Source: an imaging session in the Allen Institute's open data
# A spontaneous seizure seen through 679 inhibitory neurons of visual cortex

Forty-eight minutes into a routine training session, this mouse had what was almost certainly a seizure. For 25 seconds the inhibitory neurons of its primary visual cortex were caught up in an event that grew into rhythmic discharges, with the body jerking in step. Then cortex and body stopped together, and the network lay silent for 20 seconds. No convulsant is recorded as having been given.

The accident is informative because the same cells had just been watched for 47 minutes of ordinary life. They did not enter the seizure as one population. Many deep cells fell quiet, and then about one cell in eleven switched on, ten seconds ahead of the rest. These leaders tended to be the cells that had kept most apart from the crowd beforehand. Afterwards the superficial cells recovered within two minutes, while the deepest stayed near half their former activity for most of the twelve minutes that remained.

This is one event in one animal, with no electrical recording. The measurements describe this seizure; the mechanisms offered for them are guesses.

## The circuit and the experiment

Inhibitory interneurons are a minority of cortical cells, and they come in several families. Parvalbumin cells fire fast and inhibit the cell bodies of excitatory neurons. Somatostatin cells inhibit dendrites. VIP cells, commonest in the upper layers, mainly inhibit other interneurons. Neurogliaform cells, prominent in layer 1, spread a slow inhibition around themselves. Together they normally keep recurrent excitation from running away.

In this five-month-old female, the calcium indicator jGCaMP8s was targeted to all of these families at once, so no cell's family is known. A two-photon microscope followed eight planes, each 400 micrometres wide, from 41 to 351 micrometres deep. That runs from layer 1 to roughly the top of layer 4. It also recorded the neuropil, the mesh of labelled axons and dendrites between the cell bodies. Each plane was sampled 9.5 times a second, and because four pairs of planes were visited in turn, a rhythm common to them could be followed four times faster. Activity is given in SD, the standard deviation of a cell's own second-by-second signal before the seizure, with zero as its usual level.

The head-fixed mouse was at the first stage of learning to detect visual changes. A grating stayed on the screen and turned by 90 degrees about every ten seconds, and a prompt lick earned water. Between minutes 12 and 41 the mouse caught 70 of 128 changes, or 55%, against 24% expected from its spontaneous licking. It then largely gave up and sat almost motionless. The seizure arose out of this stillness, which also provides a fair comparison for the stillness that followed.

## The ordinary hour and its interruption

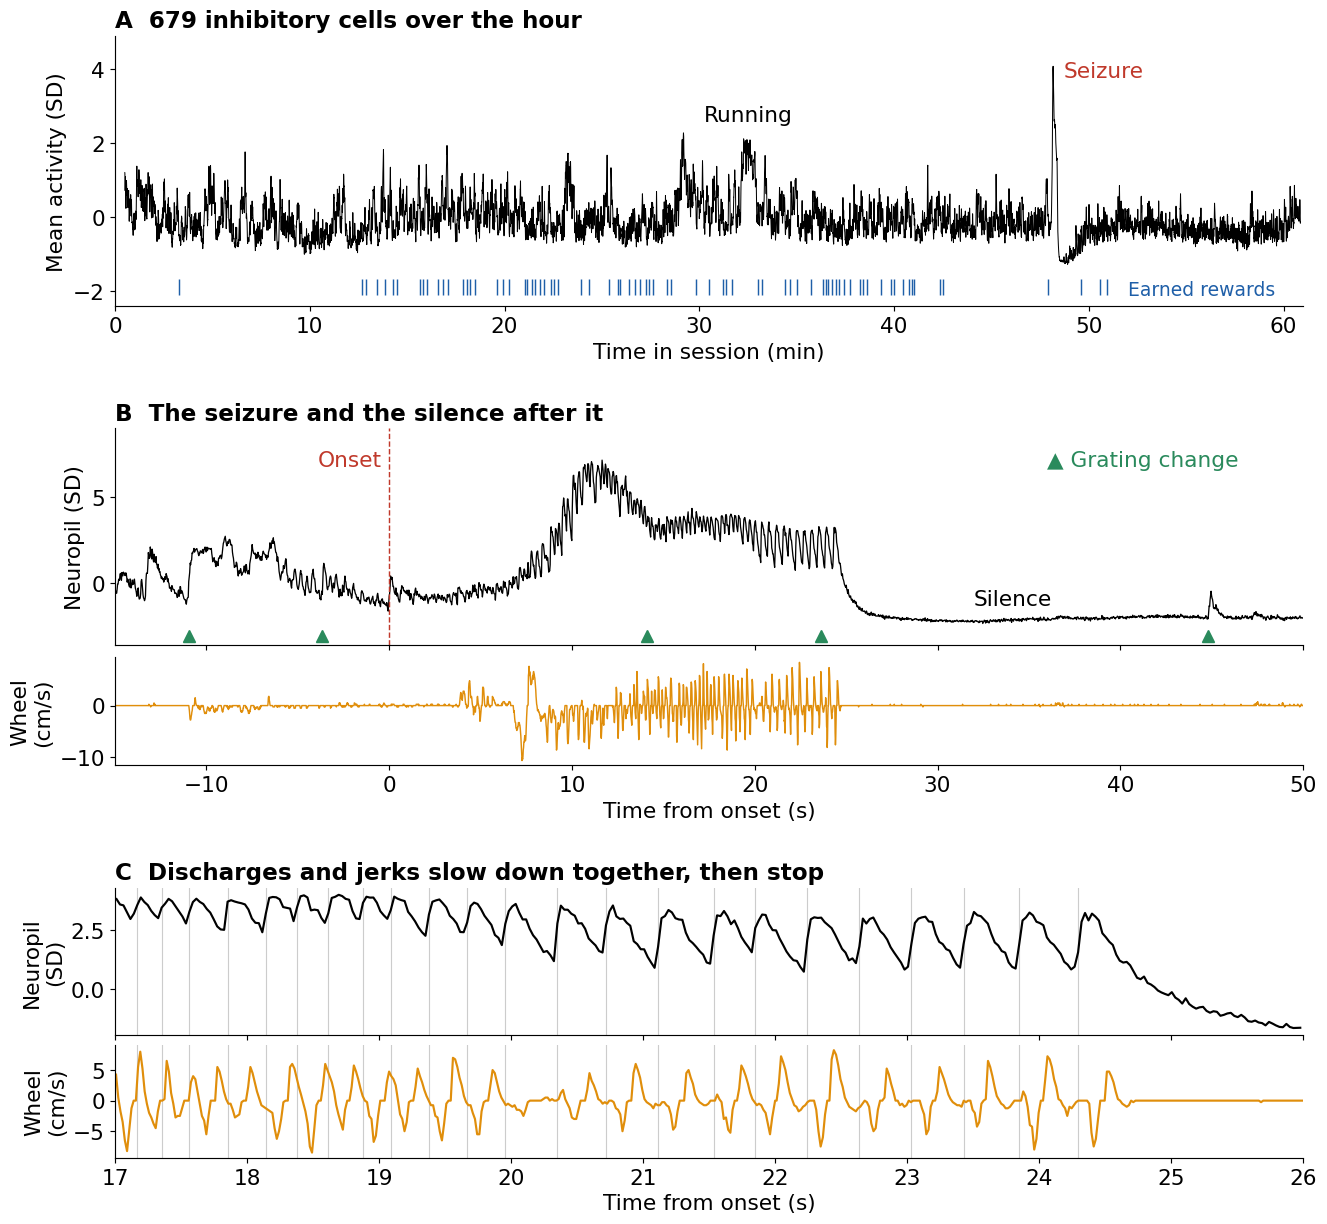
### 1. Most interneurons normally rise and fall together

Before the seizure, one shared fluctuation accounted for 35% of the cells' variance on the scale of seconds (panel A). The typical cell had a correlation of 0.59 with the average of the others. During the one long bout of running, 95% of cells were above their usual level. This fits the known activation of several interneuron families by locomotion (Pakan and colleagues, eLife, 2016), and probably reflects common arousal input.

Vision rode on top of this. A grating change briefly excited 52% of cells and suppressed 10%. The response was widespread but uneven, with a tenth of the cells supplying 40% of it. Average activity peaked within about 0.2 seconds, was back to baseline within a second, and dipped equally far below baseline at 2.4 seconds. The dip also occurred when the mouse did not lick, and probably reflects adaptation of the excitatory drive. Over the hour the response did not wear out: it was 0.08 SD in the first twelve minutes, 0.26 while the mouse worked, and 0.27 after it quit. Caught changes gave larger responses than missed ones, but differences in the preceding activity explained most of that.

Several seconds after a change, 36% of cells still distinguished the two orientations. This was not pure orientation tuning. Most preferred the same one, and at least as many cells distinguished one grating from its own 180-degree rotation, so the position of the bars, or eye movements across them, probably contributes. Deep cells were the more visual. Of those at 306–351 micrometres, 72% were excited by changes and 65% signalled orientation, against 35% and 20% at 41–159 micrometres, although the dimness of the topmost cells exaggerates this contrast.

### 2. Cortex and body discharged in a slowing rhythm

Time is counted from a small, sharp rise in the neuropil, called the onset here (panel B). Four seconds later the mouse began to move the wheel. From seven seconds on, the neuropil produced about 66 discharges, and the cells' average activity peaked at twelve seconds. The peak was 4.1 SD, against a previous high of 2.3. Fifty-seven percent of cells exceeded anything they had done in the preceding 47 minutes.

The discharges reached nearly five a second, then slowed to 2.5 a second and held that pace for the last four seconds (panel C). The running wheel rocked back and forth in step. Over the last 46 discharges, the backward jerk peaked about 0.11 seconds after the cortical rise, with half of the delays between 0.10 and 0.13 seconds. The last discharge was about as large as those before it. The next one simply never came, and the wheel stopped within half a second.

Slowing jerks, an abrupt end and subsequent silence are the familiar signature of a clonic seizure. Since the body was involved, it must have extended well beyond visual cortex. The slowing suggests that the network came to need longer to recover between discharges, but the steady final beats gave no warning of the end.

A convulsing animal shakes its brain, but shaking explains this poorly. Each pulse had the fast rise and slow decay of a calcium signal, and it began before its jerk. Of the cell bodies that clearly followed the late pulses, 153 brightened and 38 dimmed, whereas displacement should do both about equally. The dimming minority may well reflect some movement.

## The order in which inhibition was recruited

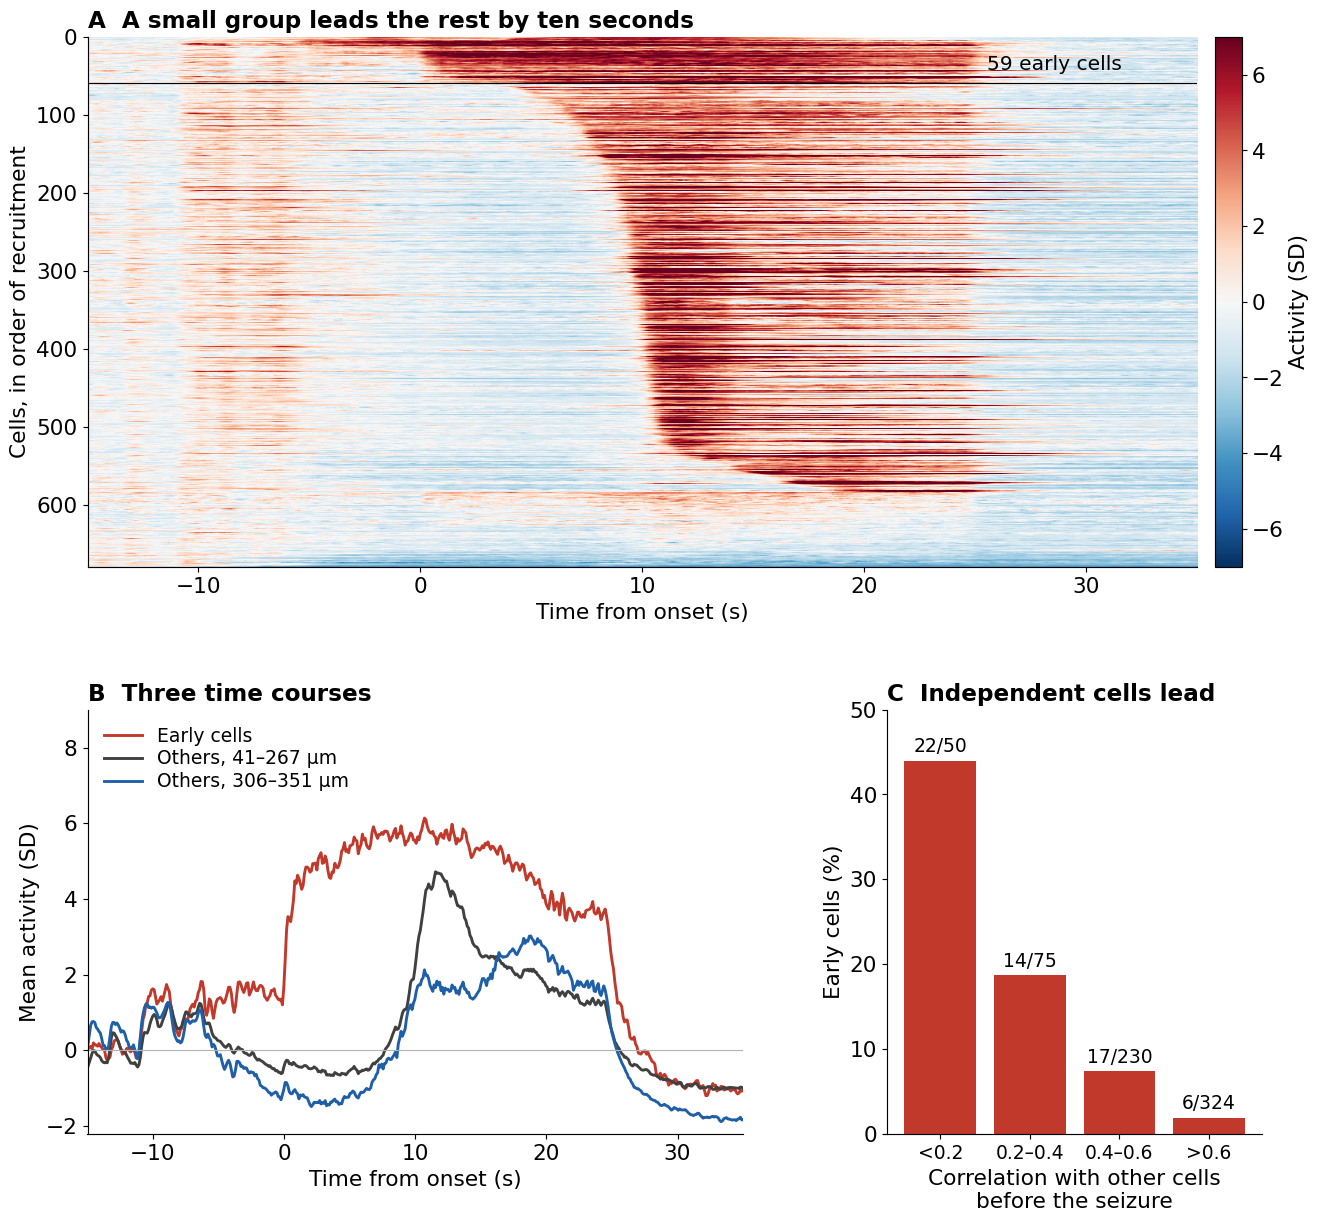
### 3. Deep cells went quiet, then 59 cells led the rest by ten seconds

In the first six seconds, 59 cells, or 9%, rose far beyond their ordinary fluctuations (panels A and B). Many stepped up within a second of onset, and as a group they held a plateau of about 5 SD. Forty-nine of them broke their own record for the session during those seconds. Only four of the other 620 cells did.

Those other cells lay at a median of 0.75 SD below their usual level. Their fall had begun about six seconds before onset and was nearly complete before the early cells stepped up. Superficial cells stayed within their ordinary range. The fall was clearest in 60 cells, all but one at 267 micrometres or deeper, which had much ongoing activity to lose. They became almost as quiet as they would be in the silence after the seizure. Rises and falls cancelled, so the population average looked entirely normal.

The early cells lay among the others in every plane, making up 4–14% of each. Their step came while the wheel was virtually still, and their cell bodies brightened over twenty times more than the surrounding neuropil. A slip of focus should make cells jump in both directions, yet at that moment 34 jumped up and only three jumped down.

Trouble seems to have preceded the onset. Eleven seconds before it, a grating change came with a free drop of water. The mouse twitched, and five seconds later the neuropil began rippling about three times a second. A third of the early cells passed 2 SD before the step. The mouse also earned a drop three seconds before onset. A change or a reward might have been a trigger, but more than 230 earlier changes and about 80 rewards had passed harmlessly.

From brain slices it is known that interneurons fire intensely ahead of an advancing seizure and hold the local tissue in check (Parrish and colleagues, Journal of Physiology, 2019). A plausible reading here is that the seizure began elsewhere, and that its long-range output drove the early cells. If so, any restraint was the work of a small minority. Their step came too late to have silenced their neighbours. Those cells may have been inhibited by the few that rose sooner, or have lost their excitatory input; excitatory neurons were not visible.

### 4. The leaders were already different in ordinary life

Before the seizure, the future early cells had a median correlation of 0.31 with the rest of the population, against 0.61 for other cells. Of the 50 most independent cells, 22 became leaders. Of the 324 most tightly coupled, six did (panel C). The typical leader also responded four times as strongly to grating changes, at 0.44 against 0.11 SD, and about half as strongly during running.

Their independence was not simply noise, because cells of the same depth and signal quality had a correlation of 0.58. Ordinary lulls also leave weakly coupled cells on top, but at about 0.4 SD, not 5. Coupling ranked a held-out leader above a non-leader 83% of the time, where chance is 50%; visual response added nothing further. The figure fell to 76% when leaders were defined by absolute brightening. Depth, position, size, brightness and signal quality together reached 69%, so plainer properties carry some of the same information.

The leaders thus came mostly from one end of a continuum, where cells follow the screen more and the animal's general state less. Their family is an open question. Parvalbumin cells are recruited first in slices, but 15 of the leaders lay within 80 micrometres of the surface, where parvalbumin cells are scarce. Neurogliaform cells live there and can switch into persistent firing under strong excitation (Suzuki and colleagues, Frontiers in Cellular Neuroscience, 2014). Against that, layer 1 cells of this kind were recruited more slowly than parvalbumin cells in induced seizures (Richardson and colleagues, eBioMedicine, 2026). The leaders may be a mixture of families that share an input.

### 5. The majority joined together, and the upper cells soon faded

Two-thirds of the population, 458 cells, joined in one surge. The middle half of them reached half their peak between 9.0 and 10.4 seconds after onset. Position and depth explained only 3% of the differences in timing, so no slow front crossed the field. That argues against spreading depolarization, the wave behind migraine aura, which would need several seconds to travel this distance.

The surge did not last equally at all depths (panel B). Among strongly recruited cells down to 267 micrometres, 204 of 326, or 63%, had lost more than half their signal by the last six seconds, while the mouse was still convulsing. In the two deepest planes only five of 73 had, counting the later silence as zero. Deep cells rose less at first but held their level, and they supplied 26 of the 40 stragglers that joined after thirteen seconds. The early cells kept about four-fifths of their signal.

Because these groups behaved differently at the same moment, general dimming of the tissue is an unlikely cause. The source of inhibition appears to have shifted during the seizure, from a scattered few, to most cells, to a set weighted toward the deeper layers. The upper cells may have lost their drive as excitatory synapses ran down, or been inhibited by the cells that persisted. They might also have become too depolarized to fire, which calcium alone cannot settle.

## What the seizure left behind

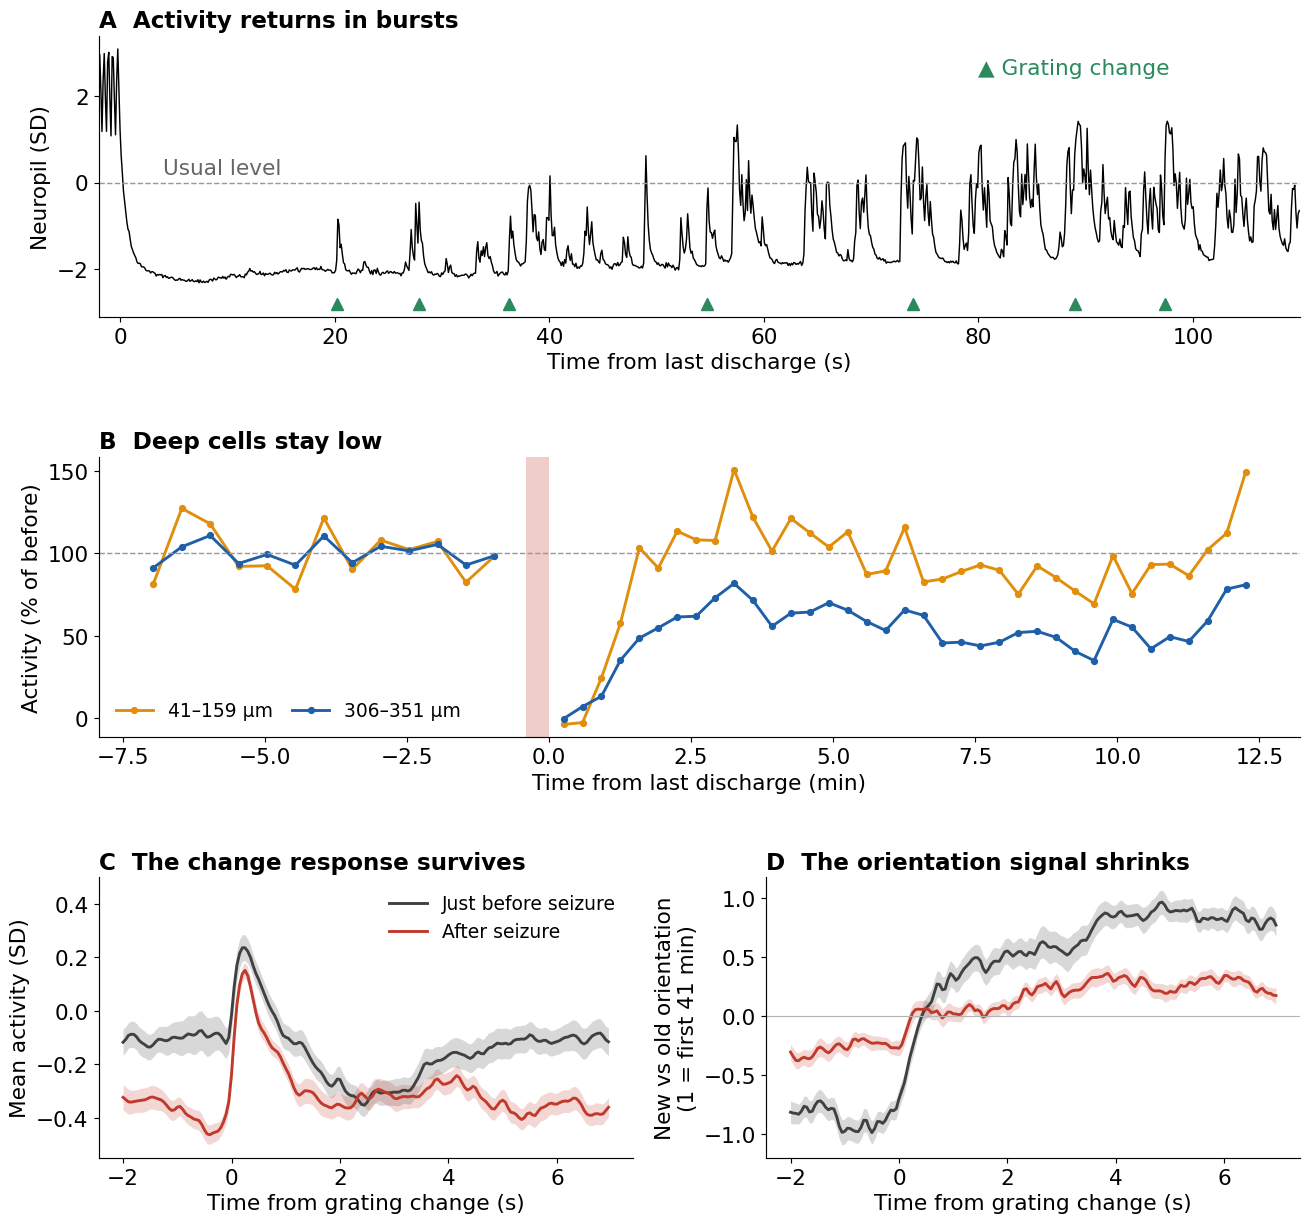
### 6. The silent cortex could still answer the eye

After the last discharge, 94% of cells fell below their usual level. Fluctuations in the neuropil shrank to 5% of normal, about a tenth of those in the quietest comparable stretch before the seizure (panel A). The grating was on the screen throughout.

The silence ended after 20 seconds, at the very moment the grating next turned. The neuropil answered with a burst at least as large as its average response before the seizure, then fell quiet again. This is a single trial, but it indicates that the path from retina to cortical interneurons was working while the network generated almost no activity of its own.

Further bursts followed, many without any stimulus, separated by flat pauses of a few seconds. They gradually merged. The mouse licked again after 30 seconds. Superficial cells regained half their activity in a little over a minute, and deep cells in a minute and a half.

The pattern resembles the alternation of bursts and silence under deep anaesthesia. One possible cause is a temporary brake on recurrent excitation, such as adenosine, which is known to surge during seizures. Sustained firing by the imaged interneurons is a poor candidate, because they were silent too.

### 7. Deep cells and the steady image stayed weak

From three to twelve minutes after the seizure, cells at 41–159 micrometres were back to 94% of their earlier activity, counting the silence as zero (panel B). Cells at 223–267 micrometres reached 68%, and the deepest only 54%. Nine in ten deep cells were below their former level. A smaller allowance for background light raises these percentages, but keeps their order. Deep cells had briefly sunk almost as low around minute ten of the session, but no earlier nine-minute stretch averaged below 77%. The network's tempo also changed: neuropil fluctuations at one to four cycles a second had 2.2 times their earlier power, although the mouse was nearly motionless in both periods.

The brief response to a change survived (panel C). It even appeared to grow, from 0.27 to 0.50 SD, but it started from a lower level and peaked no higher. What weakened was the sustained signal of which grating was on the screen (panel D). Relative to its strength in the first 41 minutes, the population's distinction between orientations was 0.81 just before the seizure and 0.28 afterwards. Once the shifted baseline was allowed for, the old pattern still identified the orientation on 96% of trials. The cells had kept their pattern of preferences at a third to a half of the strength.

A sudden change may drive interneurons directly enough to survive, whereas a steady image may need cortical amplification that had not recovered. Seizures can also cut local blood flow and oxygen for over an hour (Farrell and colleagues, eLife, 2016), which might tax the busiest cells most.

Two cautions apply. The eyes were not measured, and drooping lids or fewer eye movements could weaken the sustained signal. And when the mouse began licking vigorously in the final half-minute, the deep cells climbed to about 80% of their former level, and the superficial cells to 150%. That argues against damage or lost focus, and suggests that part of the deficit was a drowsy state that arousal could lift. The mouse caught only three of 61 changes after the seizure, but it had caught only two of 38 just before, so its poor performance cannot be blamed on the event.

## What remains open

Why this mouse seized is unknown. Some transgenic lines that express calcium indicators show epileptiform activity and occasionally full seizures (Steinmetz and colleagues, eNeuro, 2017), but that evidence mainly concerns other indicators expressed in excitatory cells. An indicator that binds calcium throughout the inhibitory population might weaken inhibition, and the cranial surgery is another candidate. One animal cannot implicate either, and even its ordinary activity may not be that of a healthy cortex.

The session does leave a testable prediction. If the early cells are a real class, the same weakly coupled, visually driven interneurons should lead any later seizure in this mouse, and they should share molecular markers or a common source of input.

